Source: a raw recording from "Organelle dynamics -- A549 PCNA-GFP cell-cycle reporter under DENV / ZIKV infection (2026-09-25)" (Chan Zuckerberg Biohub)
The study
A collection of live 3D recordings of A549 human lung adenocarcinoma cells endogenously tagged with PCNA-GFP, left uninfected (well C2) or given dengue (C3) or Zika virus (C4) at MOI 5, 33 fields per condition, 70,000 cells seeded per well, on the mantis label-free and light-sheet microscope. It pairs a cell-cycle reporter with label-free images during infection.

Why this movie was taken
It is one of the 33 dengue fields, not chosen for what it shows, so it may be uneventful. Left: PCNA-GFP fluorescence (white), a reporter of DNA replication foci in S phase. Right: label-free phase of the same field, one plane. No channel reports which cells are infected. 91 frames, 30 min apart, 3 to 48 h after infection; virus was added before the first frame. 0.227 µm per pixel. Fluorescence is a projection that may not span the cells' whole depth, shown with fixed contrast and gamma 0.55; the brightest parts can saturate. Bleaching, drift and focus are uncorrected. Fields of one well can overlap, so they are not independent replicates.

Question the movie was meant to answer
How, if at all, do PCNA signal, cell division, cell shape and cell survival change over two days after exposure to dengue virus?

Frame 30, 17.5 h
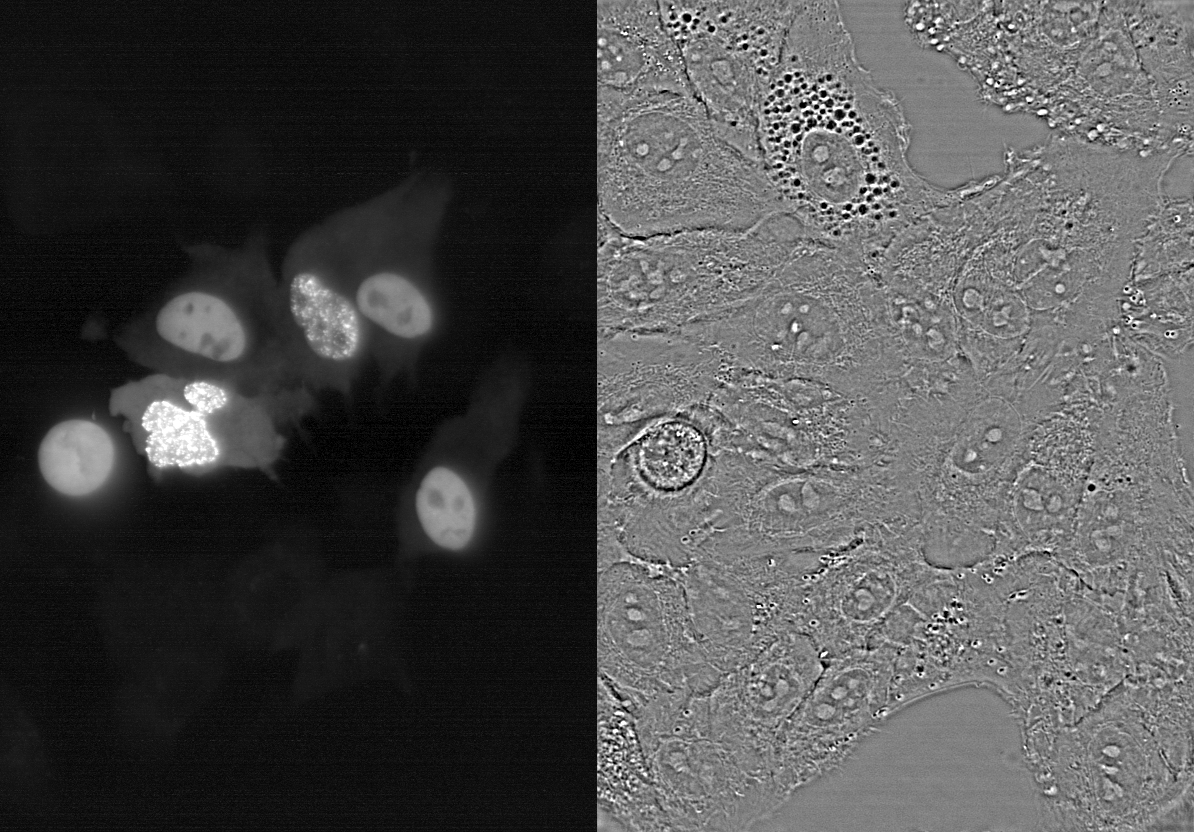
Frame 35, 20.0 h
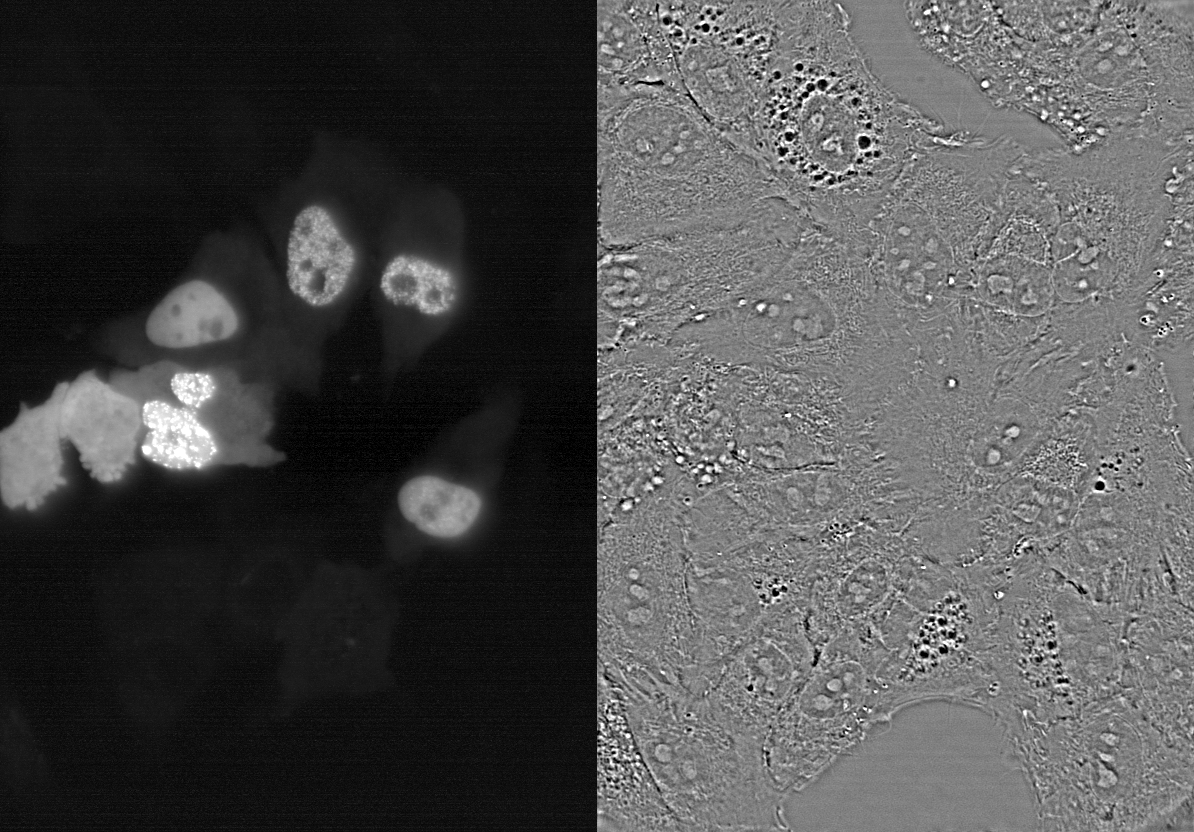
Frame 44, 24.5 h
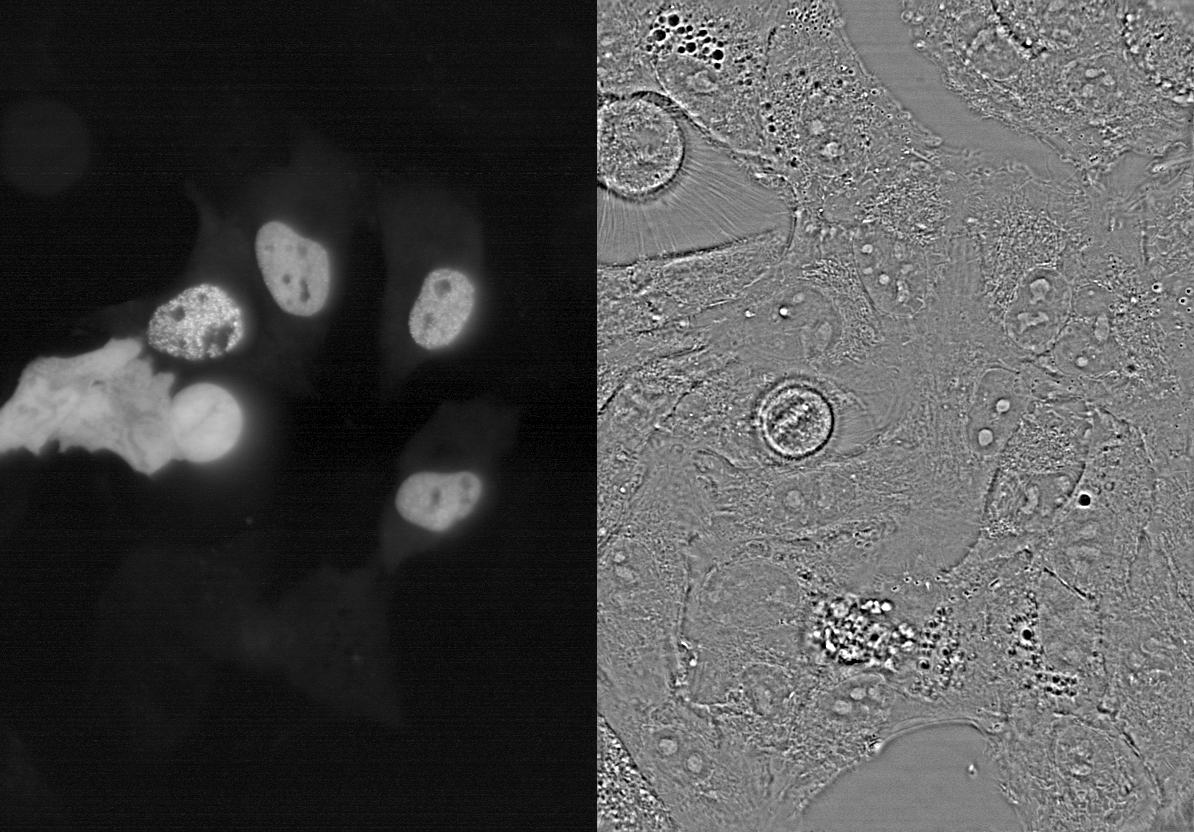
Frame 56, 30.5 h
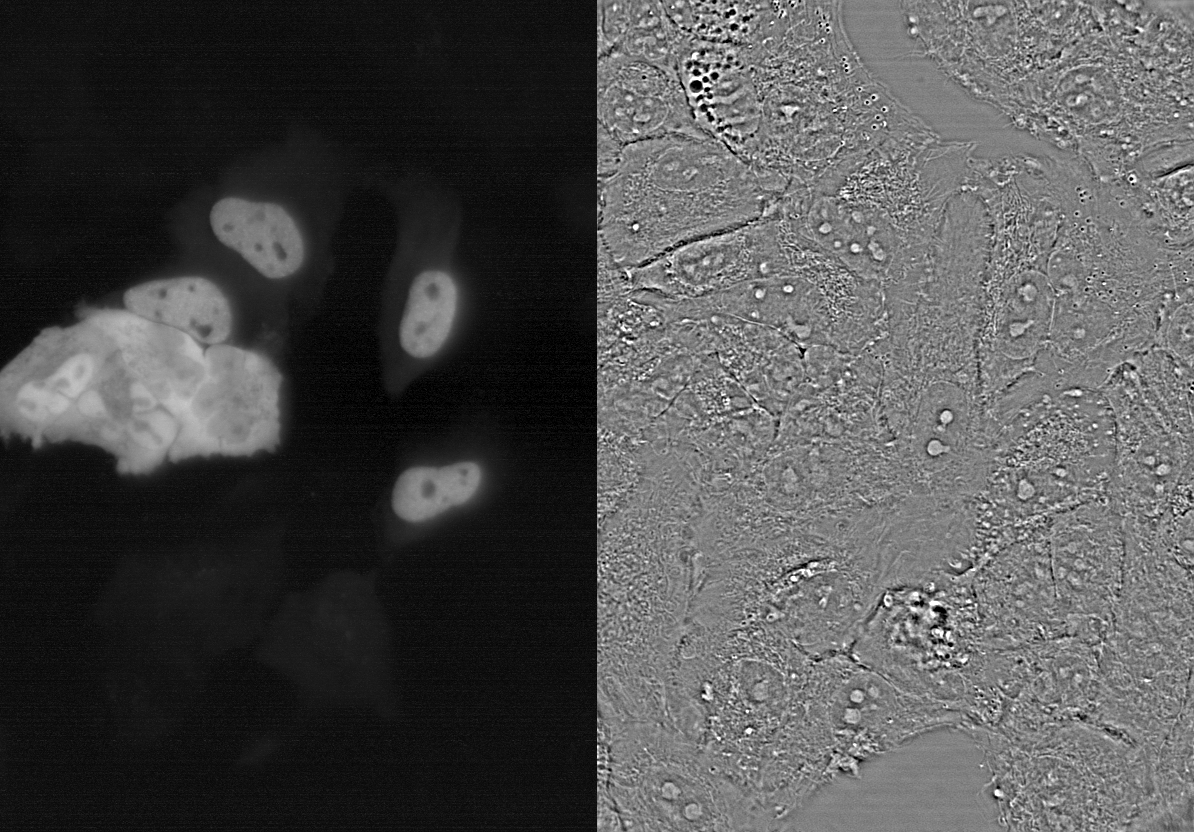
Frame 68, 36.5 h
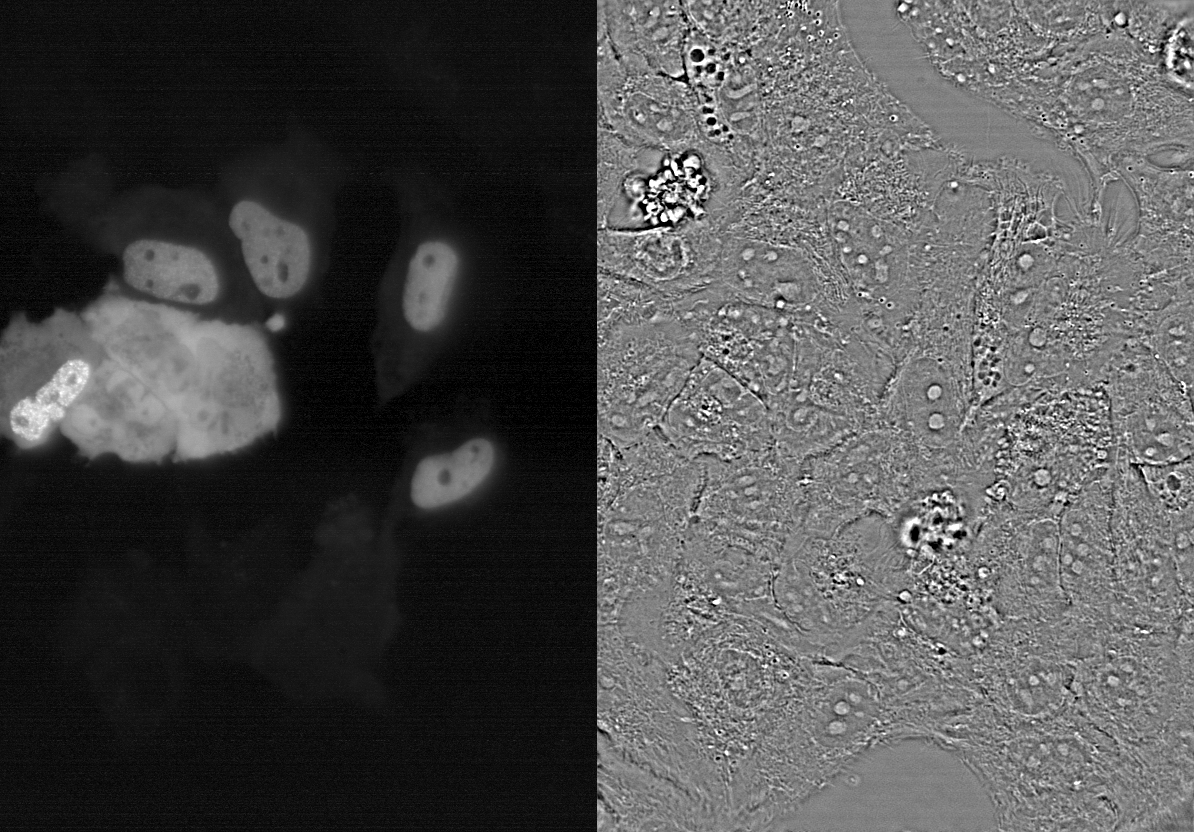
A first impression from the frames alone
Daughters stop cycling after a shortened S phase with no late-replication pattern. Seen: foci appear from 17 to 22 h, last only about 1.5 to 6 h, and then fade directly to a smooth nucleus. Both mothers passed through a coarse, sparse late pattern and divided within about 2 h of losing foci; none of these four nuclei divides by 48 h. The notes record nuclear PCNA staying near newborn level in three of them. Established: clamps unload when synthesis ends, and late heterochromatin normally replicates in coarse foci. Inference: clamps may have been unloaded or made invisible with DNA only partly copied, an arrest inside S phase rather than in G2. The PCNA-rich neighbours receive the same light, emit far more GFP and still replicate and divide, which argues weakly against GFP-mediated photodamage as the only cause. Infection is unmarked, so dengue is only one candidate.

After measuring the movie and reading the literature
Four dengue-exposed daughter cells stop DNA copying early
In one dengue-exposed field, 4 of 4 newborn cells from two mothers began copying DNA, showed only the early pattern of copying sites, lost those sites within about 1 to 7 hours (11 to 17 hours in 10 of 10 uninfected nuclei) and did not divide; whether dengue caused this is untested.

What is missing comes first. No DNA content, EdU, infection marker or raw stack is available, and neither of two other dengue fields repeats the full pattern (0 of 2). The claim is therefore limited to four cells.

In S phase PCNA gathers in foci with a fixed order: fine early foci, then rim and nucleoli, then a few coarse late foci (PMC3447815). Both mothers here (2 of 2) follow it: contrast climbs to a coarse maximum, collapses within a frame or two, and division follows about 2 h later.

Their daughters (4 of 4) do not. Foci appear 6-11 h after birth, resemble normal early S, peak at or soon after onset and fade: about 3 h in D1, 5.5 h in D2, 6-7 h in D3, about 1 h of clear foci in D4. No rim or coarse stage is seen and none divides by 48 h. Two die, at about 39.5 and 46 h. Of uninfected nuclei measured identically, 10 of 10 kept foci for 11-17 h and ended at a late maximum.

Growth points the same way. Twelve hours after onset the three measurable daughters had grown 0.98-1.28-fold against 1.47-1.65-fold in five controls. PCNA rose less too, though the lowest control (1.26) nearly meets the highest daughter (1.17). Later PCNA decline is weaker evidence, since it also occurs in a dengue-well nucleus that had completed S.

Could the projection do this? It could hide weak late foci, and faint speckle persists in D1, D2 and D4. It shows late foci plainly in both mothers and every control, and D2's nucleoli stay sharp, so an artefact producing the whole pattern is unlikely.

I infer arrest within early S (about 70%). Unseen completion followed by G2 arrest remains possible.

Cause is untested. Dengue is the leading candidate (about 45%): controls lack the pattern and three of four daughters later look sick. Across main and other2, nuclei that began S by about 12.5 h finished (5 of 5), while ordinary-level nuclei beginning after 14 h did not (5 of 5; four faded, one died). This grouping was made afterwards, and two PCNA-rich nuclei starting at about 32 and 39 h kept their foci to the end. Damage running in two families is a serious rival.

Nearest opened work: dengue represses host translation in A549 (PMC5225315), and blocking translation slows forks (PMC7366693). What is new is only the filmed fading of early S foci in these cells. Histone shortage is reported to delay PCNA unloading, which fits poorly.

Deciding test: score all 99 fields blind to condition, then fix at 26-30 h for DNA content, EdU, p21, cyclin B1 and NS3. 4N smooth nuclei would refute the reading.

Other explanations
1. S finished unseen, then G2 arrest (about 15%). For: low hydroxyurea removes mid/late patterns in cells that still complete S (PMC3447815); faint speckle persists in three daughters. Against: that S phase lengthens; the daughters' nuclei stay small, whereas a nucleus arrested after full S in other2 is 6,200-6,700 px.
2. As cause, a virus-independent damage or p21 response, inherited or light-induced (about 30%). For: only two related families in one field. Against: 0 of 10 controls under the same imaging; PCNA-rich neighbours continue to replicate.
3. As cause, an innate response in infected or bystander cells (about 15%); inseparable here. Another unknown cause: about 10%.
4. Projection, focus, bleaching or display artefact producing the whole pattern (about 5%). The archive's projection may not span the nucleus, so weak or out-of-plane late foci could be missed. Against: late foci are visible in 2 of 2 mothers in this movie and 10 of 10 controls including dim nuclei (ctl8_tL, mean about 200); nucleoli stay sharp in D2.
5. Repair foci rather than replication (<5%): foci match control early S and start 6-11 h after birth.

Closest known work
Nearest, both opened by passages. PMC5225315: dengue represses host translation in Huh7 and A549, progressive over 48 h in single Huh7 cells, without eIF2α phosphorylation; same virus and cell type, passages read do not address DNA replication or PCNA. PMC7366693: stress response or cycloheximide cuts fork progression within about 1 h through histone shortage in U2OS and suggests virus infection may diminish DNA synthesis; no flavivirus, no live PCNA.
PMC3447815 (opened by passages): live endogenous PCNA patterns; low hydroxyurea abolishes mid/late patterns but S is prolonged and completed. Same readout, different duration and fate.
Abstracts only: PMC9235186 (a picornavirus raises the S fraction), PMC5133962 and PMC9093132 (Zika p53 response, mitotic catastrophe), PMC5364389 and PMC7349641 (p21 and S phase).
Left as new: single-cell filming of early S foci fading for good in 4 dengue-exposed cells. The cause is not part of what is shown.

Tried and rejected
Duplicate frames: none. Simple bleaching: unlikely, bright colony constant (that colony also grows and synthesises PCNA, so it is not a pure bleaching control). Focus loss: rejected for D2; D3 blurs only near death. Normal variability: 0 of 10 controls short.
Went against my reading: 0 of 2 other dengue fields repeat it; other2 nuclei completed S; control PCNA gain as low as 1.26x; residual speckle in D1, D2, D4; PCNA decline is not specific to truncated S (an other2 nucleus arrested after full S fell 2.7 %/h; other3's smooth survivor fell only 1.3 %/h); an uninfected pair in other7 also stayed smooth and undivided for over 30 h, though it never started S; histone shortage is reported to delay PCNA unloading, whereas foci here fade.
Tracking failed for D1 after frame 45 and switched nuclei in crowded parts (den2_L/den2_p, den3_bot before frame 50, and brief merges among control sisters); dengue-field outcomes there were read by eye.

